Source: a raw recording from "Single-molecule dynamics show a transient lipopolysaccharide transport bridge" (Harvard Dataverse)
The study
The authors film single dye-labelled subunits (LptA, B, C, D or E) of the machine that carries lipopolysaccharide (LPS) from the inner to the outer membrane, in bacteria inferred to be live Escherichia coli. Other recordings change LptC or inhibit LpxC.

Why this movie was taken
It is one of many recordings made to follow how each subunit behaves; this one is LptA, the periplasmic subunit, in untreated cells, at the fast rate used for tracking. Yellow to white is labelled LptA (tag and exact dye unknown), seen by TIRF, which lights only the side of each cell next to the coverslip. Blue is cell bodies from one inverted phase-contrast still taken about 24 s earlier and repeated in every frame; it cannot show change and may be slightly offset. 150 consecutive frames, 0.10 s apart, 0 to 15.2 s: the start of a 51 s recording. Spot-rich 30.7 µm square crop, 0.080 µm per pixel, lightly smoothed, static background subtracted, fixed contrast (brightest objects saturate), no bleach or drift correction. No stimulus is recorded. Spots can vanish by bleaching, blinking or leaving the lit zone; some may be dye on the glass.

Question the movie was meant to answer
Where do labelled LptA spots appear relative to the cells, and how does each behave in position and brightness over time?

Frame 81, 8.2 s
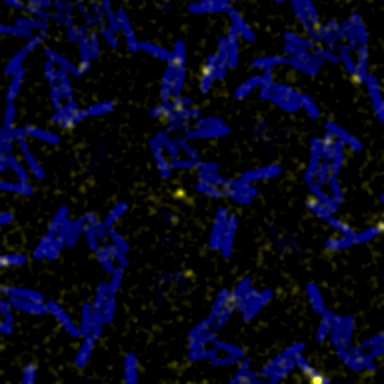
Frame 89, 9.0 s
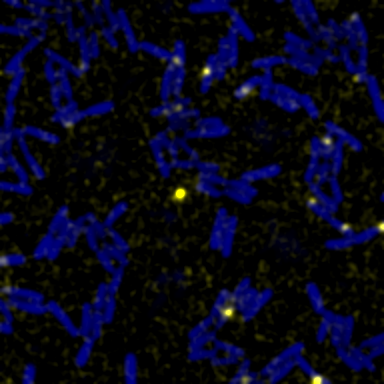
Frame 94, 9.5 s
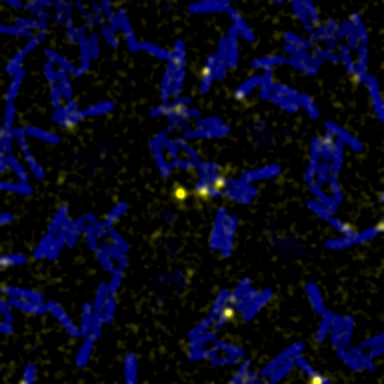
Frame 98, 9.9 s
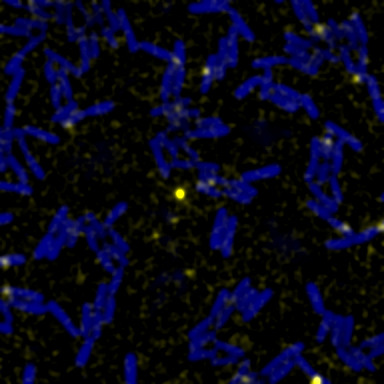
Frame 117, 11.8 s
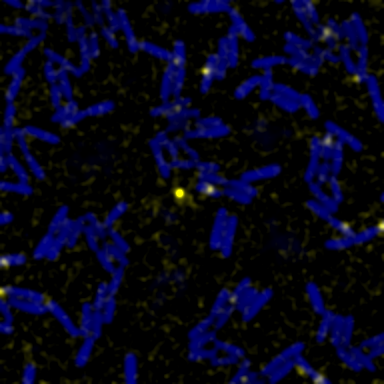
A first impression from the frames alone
LptA spot appears mid-movie and then stays to the end. Seen: no clear spot at 7.3 s. A compact spot is present at 7.8 s and in every later contact-sheet frame to 15.2 s, at essentially one place, so it is held for at least about 7 s. No note mentions it. Most other fixed signals were already there at the start, so this is a rare long hold whose beginning is in view. Inference: it could be LptA joining a stable Lpt bridge. A dye switching on, or dye settling on the glass, would also give a late, lasting spot.

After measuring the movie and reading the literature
LptA spot switches on, then stays put
One spot of labelled LptA appears within a tenth of a second over a bacterium and then does not move for at least 7.5 seconds, but similar spots also appear on bare glass, so the movie cannot tell protein capture from a dye switching on or sticking.

LptA is the soluble link of the bridge that carries LPS across the periplasm. A free LptA should blur at 0.1 s per frame; one locked in a bridge should be a fixed spot (general knowledge). The reader saw a spot appear mid-movie on a rod at the left edge and stay.

What cannot be tested comes first. These files hold no partner subunit in a second colour, no frames after 15.2 s and no view beyond the crop edge, so joining a bridge is untested.

What is seen, in one event: nothing above noise for 76 frames, then full brightness in a single frame, 77 (about 7.75 s, slightly later than stated), and on in all 74 remaining frames. Its scatter is about 42 nm, and its mean square displacement is nearly flat out to 40 frames. The excerpting matters: the crop can hide an arrival, since the spot lies about 0.27 um from the edge, and the clip cuts off the end of the hold. The stated processing is spatial smoothing and one static background, which would not create a one-frame onset, and no focus, brightness or splice event coincides.

The visible cell showed no moving molecule beforehand; one of equal brightness spread over it would have been detected. It could still have come from the unseen part. Frame 77 is slightly broad and displaced, as a late arrival might be, but the evidence is marginal.

Two counts pull in different directions. Of 31 late-starting holds in four LptA movies, 28 lie on or within half a micron of cells, though some are mobile or blended. Among the abrupt, fixed, precursor-free ones, the class this spot belongs to, only 2 of 4 do (5 of 8 for a shorter hold), not significantly more than chance (P 0.41 and 0.09). Off-cell spots of this kind appear in two of three replicates, lie about a micron or more from any outline, and overlap in brightness. They are unlikely to be Lpt bridges. So a one-frame onset and a long hold do not by themselves show bridge joining. The same kind of screen finds no late holds in one LptC and one LptE movie, although it recovers injected ones there; labelling may differ.

I conclude: probably LptA held in the envelope (about 65%), with capture and dye switching about equal, and sticking to glass a serious rival (about 28%). The source paper could not be opened; its title reports a transient bridge, and PMC11898776, which I opened, credits it with detecting bridge formation. Nothing is left as new beyond one ambiguous example.

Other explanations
1. An already held LptA whose dye leaves a dark state, or which enters the lit zone: about 30%. For: full brightness in one frame at an already fixed position, no precursor. Against: 0 off frames in 74 and 0 on frames in 76; dye unknown. 2. Dye or labelled debris settling on glass at the cell's position: about 28%. For: abrupt, fixed off-cell look-alikes, x150 y234 frame 104 (>=4.8 s, about 1 um off the outline) and x207 y40 frame 40 (5.5 s) in 1880-004, and x213 y56 frame 20 in 1885-003, 35 px off. Chance alone predicts about 1.0 of the 2 near-cell 4 s events and 1.5 of the 5 near-cell 2 s events. Against: position on the midline. Brightness does not separate them: clean off-cell amplitudes 102, 202, 267; near-cell 128-204; focal 133-143. 3. Molecule in the cropped part of the cell, or an aggregate: about 7%, untestable. 4. Focus shift, splice, saturation or display artefact: under 1%.

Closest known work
Nearest that I opened: PMC11898776 (passages), which says single-molecule experiments have detected Lpt bridge formation in E. coli, citing the source paper. Same: organism and bridge. Different: it tracks LPS by lectin and LptD-Halo by localisation, not LptA holds. Left as new: nothing beyond one more example. PMC10842706 (source, not openable): title reports transient bridges by single-molecule dynamics. PMC11301680 (opened, passages): in E. coli, TMR switches repeatedly between dark and bright states, JFX650 does not, and mobile molecules can be lost and reappear; supports the dye rival in principle, dye here unknown. PMC10794137 (opened, passages): bridge contains soluble periplasmic LptA; no live single-molecule result in the passages seen. PMC8727689 (not opened, abstract opening only): Lpt machinery stability in E. coli.

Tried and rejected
Dim precursor in frames 75-76: noise. Mobile signal on the visible cell before onset: not found; the injection control works at full and half flux but fails at quarter flux (14 of 38). Slow creep of the spot: not found. Global artefact: not found. Brightness as proof that the spot is in a cell: dropped, because a wider sample overlaps. Cell enrichment as proof for this abrupt class: dropped. Following the spot to 51 s or into the full field: not possible here. Poor comparison fits (main x177 y88, x327 y167, x189 y300) were not used. The clean screen misses the edge event x0 y292 of the main movie, which the loose screen found; counts are small and depend on cut-offs.

